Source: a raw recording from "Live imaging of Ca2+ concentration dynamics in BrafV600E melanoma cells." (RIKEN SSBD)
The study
The authors ask what triggers Ca2+ transients in mouse tumour cells, used as a proxy for prostaglandin E2 secretion. The collection holds intravital two-photon movies, whole-mouse bioluminescence, and 3-minute recordings of cultured melanoma cells, parental or Tbxa2r knockout, taken in sequence in six dishes as medium and then thromboxane receptor agonists were added.

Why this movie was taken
It is one step in one knockout dish. Serum-starved BrafV600E mouse melanoma cells lacking the thromboxane A2 receptor (Tbxa2r) express the calcium sensor GCaMP6s and receive 500 nM I-BOP, an agonist of that receptor. The moment of addition is not recorded (inferred: around the start). Inferred earlier steps: medium 12 min, 10 nM I-BOP 8 min and 100 nM I-BOP 4 min before; no washout is recorded. Wide-field, 40x, 0.568 µm per pixel, 19 frames about 10 s apart (4 s exposure), 0 to 180 s. Left: GCaMP6s in grey, brighter when cytosolic Ca2+ rises, fixed contrast, gamma 0.7. Right: dF/F, black (0) through red and yellow to white (1 or more), relative to each pixel's 20th percentile over the movie, with field-wide changes subtracted. Movement and focus shifts also appear in dF/F; a rise lasting the whole movie does not. Images are binned 5 x 5 and lightly smoothed.

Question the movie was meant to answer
Does cytosolic calcium change in cells without the thromboxane A2 receptor when 500 nM I-BOP is given, and if so, in which cells and when?

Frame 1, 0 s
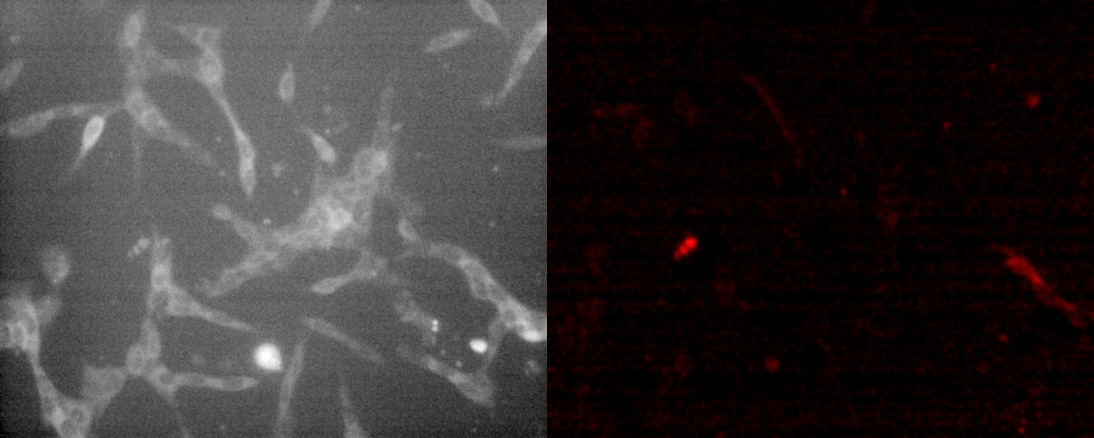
These melanoma cells carry BrafV600E, which keeps the MAPK pathway active, and GCaMP6s, which brightens when cytosolic Ca2+ binds it. In other cells, agonist-bound thromboxane receptor couples through Gq to phospholipase C; the IP3 this makes releases Ca2+ from the endoplasmic reticulum, and pumps then clear it over seconds to minutes. Such a rise can activate cytosolic phospholipase A2, freeing arachidonic acid for prostaglandin E2 synthesis, which is why Ca2+ serves as the proxy here. Without Tbxa2r, I-BOP should lose its main entry point, so a broad response to 500 nM would point to another receptor or to the disturbance of adding fluid.

The cells are mostly at rest: spindle-shaped cells, some solitary and others joined in strands and a central cluster, show moderate sensor signal, in many of them around a dimmer nucleus, and almost no dF/F. The exception is one elongated stretch of the right-hand strand, one cell or perhaps two, where dF/F is modestly raised, probably a spontaneous or already decaying transient, though a small movement could add to it. The very bright round bodies are probably rounded or dying cells, and their steady brightness need not mean signalling. The small beaded cluster with high dF/F looks like drifting fragments. With addition time unrecorded, this frame cannot serve as a certain pre-drug baseline.

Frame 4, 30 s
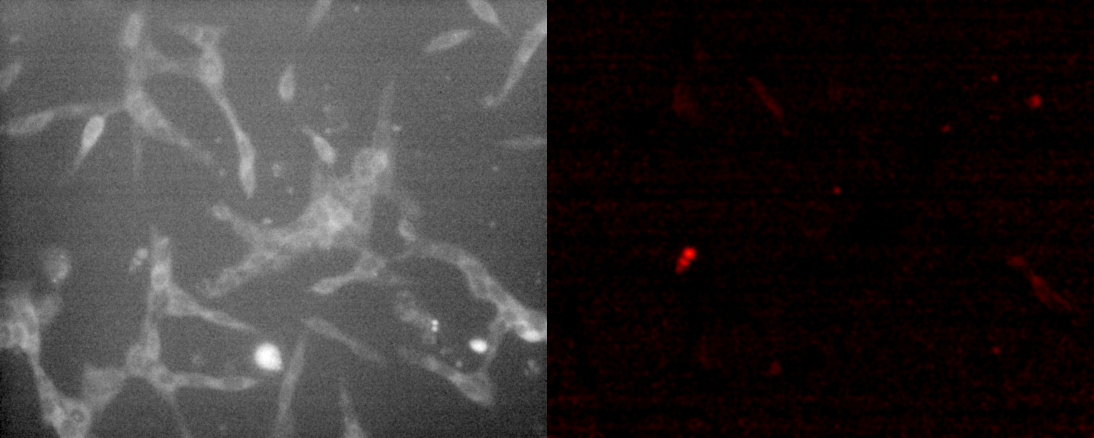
The active stretch of the right-hand strand, an elongated cell or two in line along its outer margin, is returning toward rest: its dF/F holds near the starting level for the first 10 s, drops by 20 s and is faint by 30 s, while the cells keep their place and the neighbour on the inner side stays flat. This supports the earlier reading of a transient already under way, with its onset before the recording. SERCA pumps returning Ca2+ to the endoplasmic reticulum and plasma-membrane pumps exporting it probably drive the fall. A small focus change could contribute, but the sensor's own Ca2+ release, with a half-time below 1 s [PMC5138832], is too fast to matter at 10 s intervals.

The solitary bright spindle cell and one cell in the central cluster also dim over these 30 s. They may be ending small earlier transients, or the image may be softening slightly.

No other cell starts a clear rise. The faint signal along the narrow neck of an upper spindle cell persists weakly. Field-wide subtraction could hide a uniform response, but sensor brightness does not rise across the cells either. If I-BOP was already present, this silence fits loss of its receptor, since Gq-driven release usually begins within seconds to tens of seconds in other cells; with addition time unknown, it is not yet proof.

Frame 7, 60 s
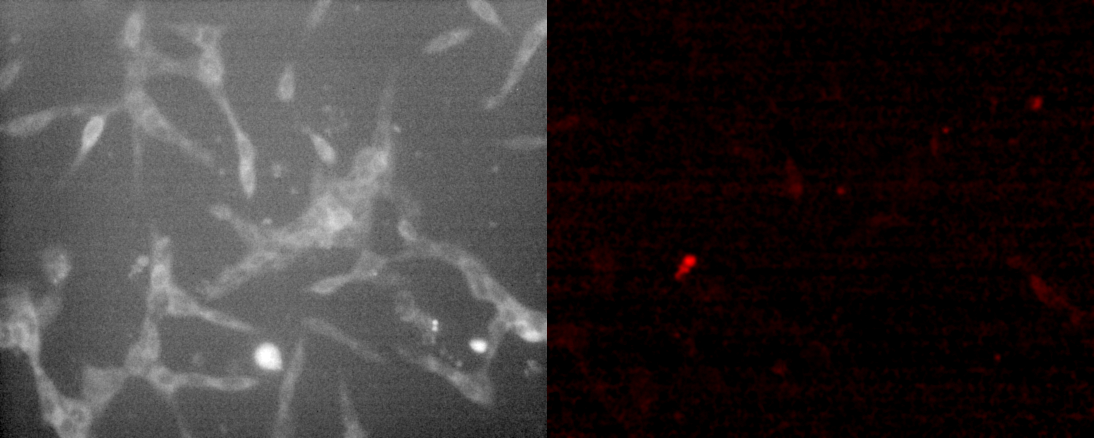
One elongated cell, or two in line, along the outer margin of the right-hand strand gives a second Ca2+ rise while the other melanoma cells remain nearly quiet. Its dF/F picks up again at 40 s and fades gradually through 50 and 60 s. In the lower part this second rise exceeds the signal present at 0 s and GCaMP6s itself brightens, whereas the upper part regains less than half of its earlier level. Repeated Ca2+ release, as IP3 receptors and store refilling produce in other cells, or a shift of activity toward the lower end or a second cell, would fit. Three frames of signal make a momentary focus shift less likely.

The neck of the upper spindle cell loses its faint signal while its lower body gains one at 60 s, where the sensor brightens slightly. The neck does not shift sideways, so a small Ca2+ rise or a change in focus are the remaining readings. One cell in the central cluster also steps up slightly at 60 s.

No coordinated response or convincing cell-to-cell spread appears in the first minute. If I-BOP was added near the start, this strengthens the case that these cells cannot readily detect it without Tbxa2r, though a slower response remains possible.

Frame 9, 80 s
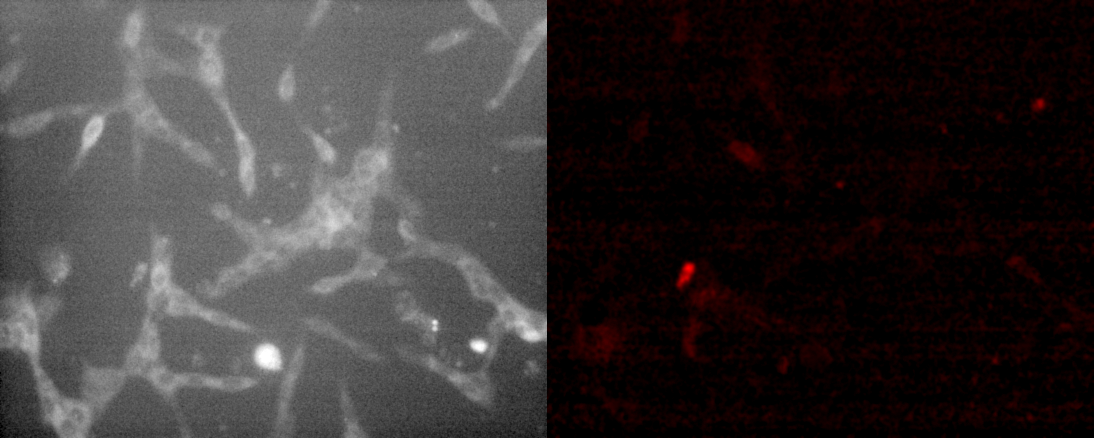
Small, low-amplitude changes now appear in several melanoma cells, but nothing like a field-wide receptor response. The clearest are at the far end of the slanting arm in the upper-left branched group, where dF/F rises by 70 s and holds at 80 s, and in the uppermost cell of the same group, which rises at 70 s and is already weaker at 80 s. GCaMP6s itself brightens in both while their outlines stay in place. Small local Ca2+ releases from the endoplasmic reticulum, or Ca2+ entry, are therefore plausible, although a slight focus change remains possible.

The branched cells at lower left gain a fainter, diffuse signal by 80 s, and the lower body of the upper spindle cell keeps its weak signal to 70 s. A blurred patch at 80 s lies mostly in the cell-free gap beside the left-edge cluster, so it is more likely out-of-focus material than a cell responding. The right-hand strand meanwhile fades further, with no third rise.

If I-BOP went in near the start, weak activity in a minority of cells more than a minute later looks more like spontaneous flicker than a Gq response. The loose grouping of these changes within about 20 s means that late drug arrival or slight refocusing cannot be excluded.

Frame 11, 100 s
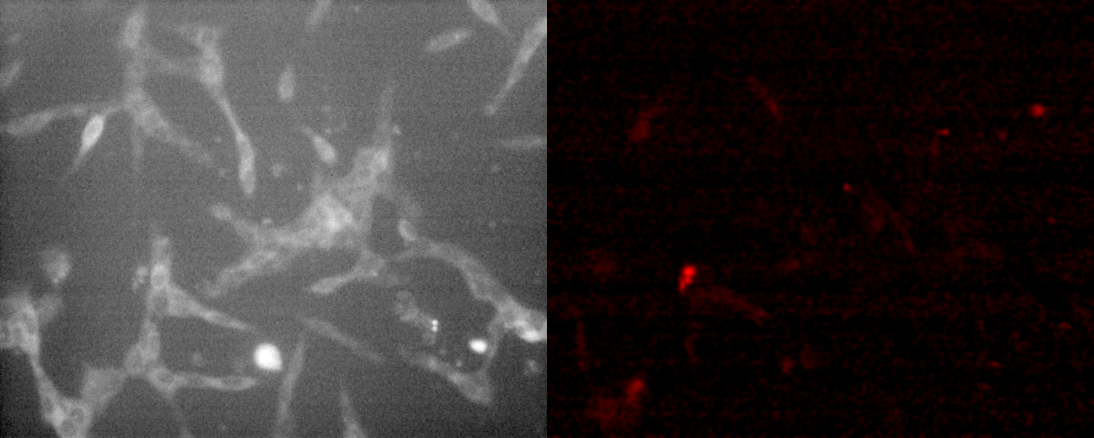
Weak calcium-like changes are still scattered among these Tbxa2r-null cells, without a shared time course. The slanting arm in the upper-left branched group loses its dF/F signal between 80 and 90 s, its sensor signal dims too, and the uppermost cell of the group returns to baseline; both fit small rises ending, though a slip out of focus is possible for either. The nearby solitary bright spindle cell, whose sensor signal has been climbing slowly since about 50 s, gains a modest dF/F signal by 100 s. The lower arm of the central cluster shows a faint diffuse signal mainly at 90 s.

The most conspicuous change is at lower left, but it is probably not signalling. The blurred patch from the cell-free gap reaches the corner of the flat cell at 90 s and lies over it at 100 s, moving at roughly 1 µm/s. A slow wave carried by gap junctions or released ATP can have such a speed, but this patch crossed a space without cells, so drifting material is the better explanation. The faint signal in the cell next to the flat one from 90 s could be a small rise or stray light.

The lower-left branched cells keep faint dF/F along one arm while the other fades. Such unsynchronised changes still argue against a broad Gq response to I-BOP.

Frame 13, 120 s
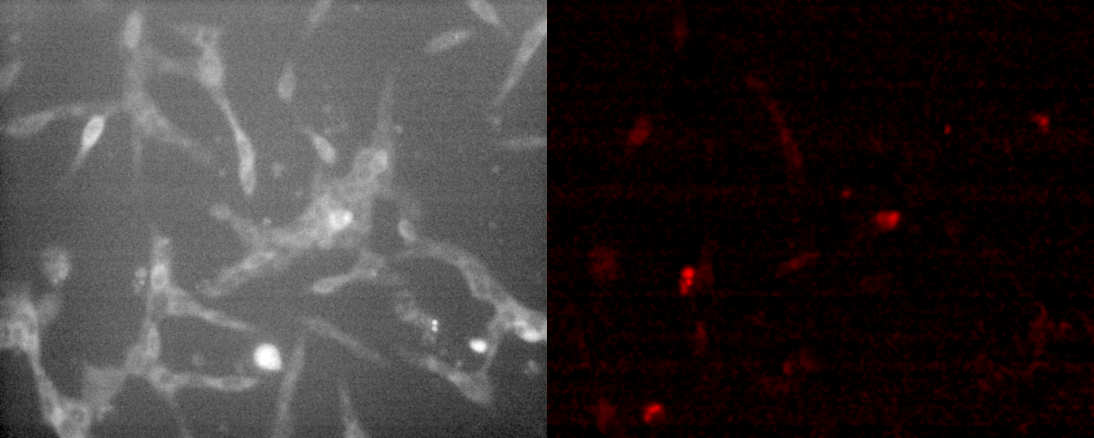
One cell, or two closely apposed cells, in the central cluster now begins the strongest Ca2+ rise of the recording so far. A faint dF/F signal at 110 s strengthens within 10 s into a compact, two-lobed patch, and GCaMP6s itself brightens there. The tissue immediately around it does not dim, as it would if the same light were merely brought into focus, so a real rise is likely; a rounded cell settling into focus is not fully excluded. Store release through IP3 receptors, perhaps with Ca2+ entry, is a plausible source. The adjoining cells stay quiet, so there is no spread so far. A lone onset this late looks more spontaneous than a Gq response to I-BOP without its receptor.

The solitary bright spindle cell holds its modest signal. Its sensor brightness is now about a third above its level at 40 s, while its position and outline hardly change, so a small, slow rise is more likely than movement. Along the upper spindle cell's neck, a thin lengthening streak could be a local rise or a focus change, since the neck does not shift sideways.

At lower left, the compact patch keeps its form as it moves steadily past the flat cell and comes into focus as a fragment, which confirms drifting material.

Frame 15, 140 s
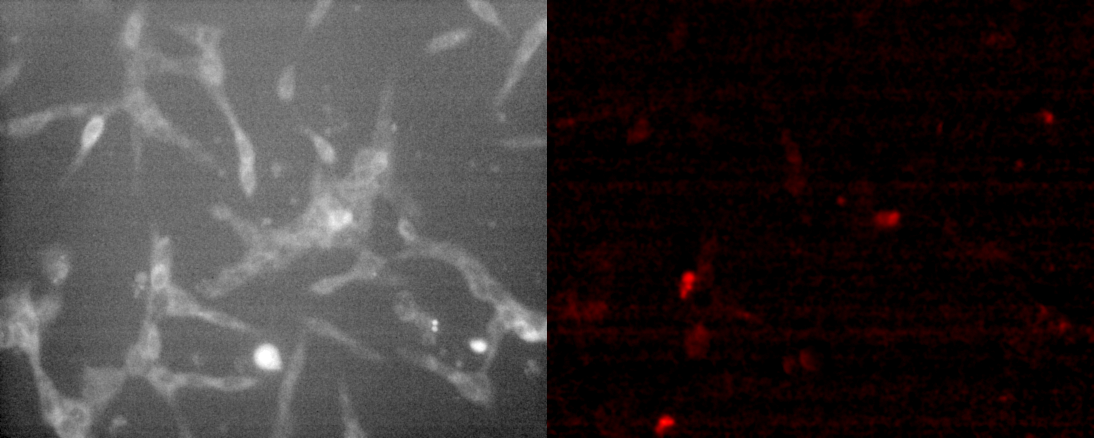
The active cell, or pair of cells, in the central cluster reaches the peak of its Ca2+ rise at 130 s and has already lost about 30% of it by 140 s, with GCaMP6s still clearly bright at the same place. Clearance has therefore begun, yet most of the rise remains. Continued Ca2+ entry or repeated store release could sustain it; the sensor itself, with a release half-time below 1 s [PMC5138832], could not. The cells it touches stay near baseline, so it still recruits no neighbours convincingly.

The uppermost cell of the upper-left group brightens again, most at 130 s and less by 140 s, about a minute after its first small rise. The solitary bright spindle cell holds its signal at 130 s and is fading at 140 s, consistent with a slow, small transient ending. In the lower-left branched group, the lower cell body gains weak dF/F by 140 s, but a darkened spot near the branch point makes a focus or shape change plausible.

The compact patch at lower left keeps drifting away from the flat cell, as loose material would. More than two minutes in, no shared response to I-BOP has emerged.

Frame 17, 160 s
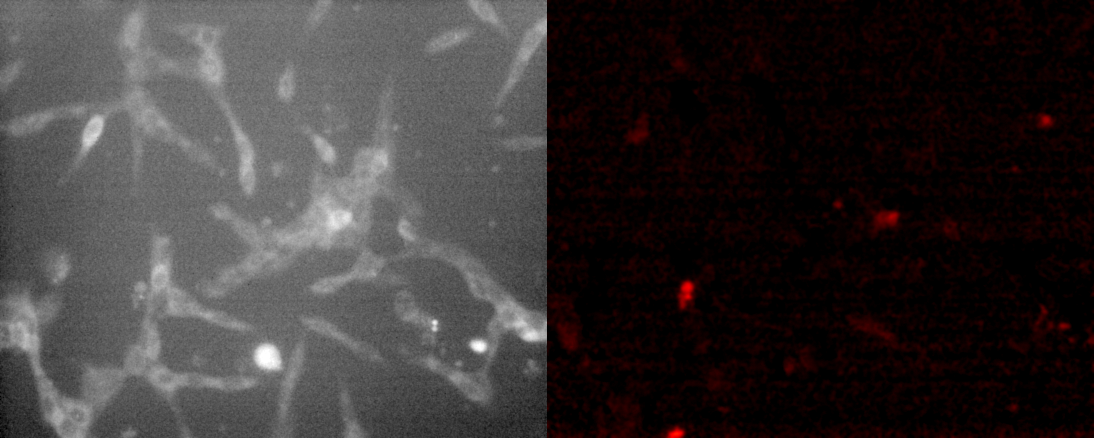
The active cell, or pair of cells, in the central cluster is slowly clearing its Ca2+ rise. After the sharper drop by 140 s, its dF/F weakens only a little by 150 s and again by 160 s, while GCaMP6s there stays brighter than in the adjoining cells. Such a shoulder suggests that SERCA and plasma-membrane pumps now only slightly outpace continuing Ca2+ entry or release. The sensor follows Ca2+ far faster than this, so it does not explain the slow fall, though a rounded cell shifting focus could contribute. The adjoining cells still do not join in.

The weak signal in the lower-left cell body has largely gone by 150 s. The upper spindle cell dims along its neck by 150 s and in its lower body by 160 s, below its brightness earlier in the recording, which could mean falling Ca2+ or loss of focus. The left-edge cluster shows faint, shifting patches that never settle in one cell. A separate spindle cell below the central cluster gains faint dF/F along its length at 160 s. It could be starting a small rise, but a single frame cannot exclude movement.

At 160 s, the knockout cells still show isolated activity rather than a shared response to I-BOP.

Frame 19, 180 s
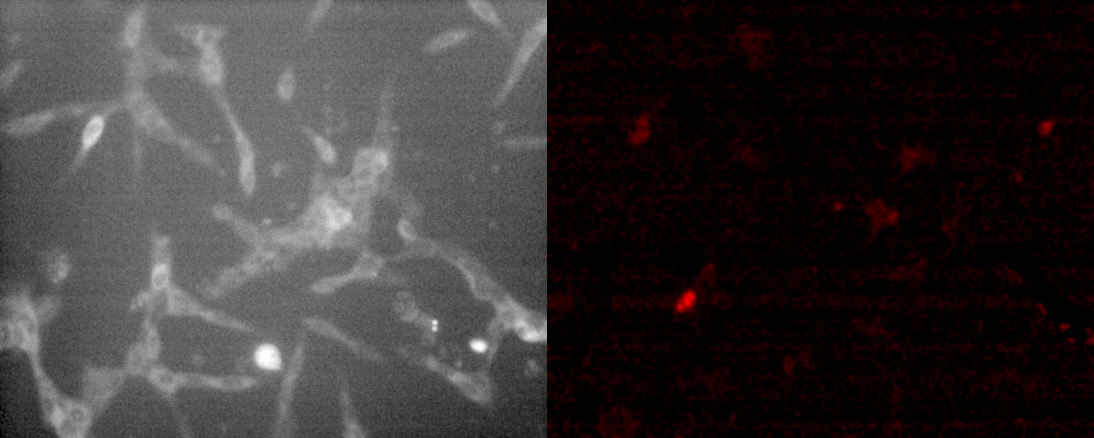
The active cell, or pair, in the central cluster completes most of its recovery: its dF/F holds at 170 s, then falls by about half and loses its compact core by 180 s, about a minute after the rise became clear. Fainter dF/F reaches the adjoining cell area, and weak patches appear at the cluster's upper end and in the upper part of the upper spindle cell. IP3 or Ca2+ passing through gap junctions could recruit neighbours weakly, but patches appearing together in separate places in one frame fit a slight focus shift at least as well.

The solitary bright spindle cell brightens again, faintly at 160 s and clearly at 170 and 180 s. Its outline stays in place, so a second small release is more likely than a moving edge, though focus may contribute. The spindle cell below the cluster keeps its faint signal to 170 s and fades by 180 s, too weak to call a transient. The active stretch of the right-hand strand now looks dimmer and thinner than at any earlier time. The beaded fragments still shift beside the branched cell.

Over three minutes, only isolated cells changed. This fits I-BOP needing Tbxa2r for a population-wide response, but that needs parental cells for comparison and a known addition time.

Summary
In these BrafV600E melanoma cells, GCaMP6s reports cytosolic Ca2+, which in other cells rises when Gq-coupled receptors make IP3 and open endoplasmic reticulum stores, and falls as pumps clear it. Thromboxane receptor agonists, I-BOP included, normally use this route [PMC13039517]; these cells lack Tbxa2r. Most stayed near baseline for three minutes. At 0 s, one stretch of the right-hand strand was already raised; it faded by 30 s and rose again at 40 to 60 s, mainly in its lower part. From 60 to 100 s, weak changes appeared in several cells, including the uppermost cell and an arm tip of the upper-left group; some may be focus. A compact lower-left patch came out of a cell-free gap, drifted past a flat cell and is loose material. The strongest rise began at 110 to 120 s, when one cell or a close pair in the central cluster brightened, peaked at 130 s, lost about 30% by 140 s, held a shoulder to 170 s and fell by 180 s. Weak signal beside it and at the cluster's upper end at 180 s may be limited spread or refocusing.

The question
The movie answers partly. Cytosolic Ca2+ probably changes in a few knockout cells, but no shared response is seen. The right-hand strand is active at 0 to 10 s and 40 to 60 s; the central-cluster cell or pair from 120 s, fading at 180 s. The solitary bright spindle cell is a weaker candidate, at 100 to 130 s and 170 to 180 s, as is the uppermost cell, at 70 to 80 s and 120 to 130 s. Isolated, staggered events fit spontaneous activity better than an I-BOP response: a parental dish recorded before any addition also shows a few cells rising late, and a second knockout dish given 500 nM shows only isolated rises. By contrast, in a parental dish given 500 nM, several cells flash strongly within the first 30 s; a later, broader brightening there comes with a change in focus and is harder to read. Unknown addition time, earlier doses, denser parental cultures, field-wide subtraction, a baseline blind to sustained rises, slight image softening over the recording and no ionophore control prevent proof that Tbxa2r is required.

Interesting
1. The central-cluster event lasts about a minute, with little convincing spread. GCaMP6s follows Ca2+ within about a second [PMC5138832], so the shoulder is not sensor lag. Melanoma cells may sustain Ca2+ without Tbxa2r, through store-operated entry or repeated release, while being weakly coupled to neighbours. Confidence is moderate for the rise, low for the mechanism. Test with faster confocal imaging, Ca2+-free medium, Orai or IP3-receptor inhibitors, and dye-transfer assays of gap junctions.

2. The solitary bright spindle cell and the uppermost cell each brighten twice, about a minute apart, without shifting their outlines. They could be slow intrinsic oscillators, or focus changes could mimic this. Confidence is low to moderate. Test with longer drug-free recordings and a Ca2+-insensitive reference fluorophore, comparing event rate with sensor level.

3. The beaded cluster beside the lower-left branched cell creeps about 30 µm in three minutes yet stays fluorescent throughout. It may be apoptotic bodies or large vesicles carrying GCaMP6s, possibly shed under serum starvation. Confidence is high for movement, low for identity. Test with annexin V, a membrane dye and caspase inhibition, with and without serum.

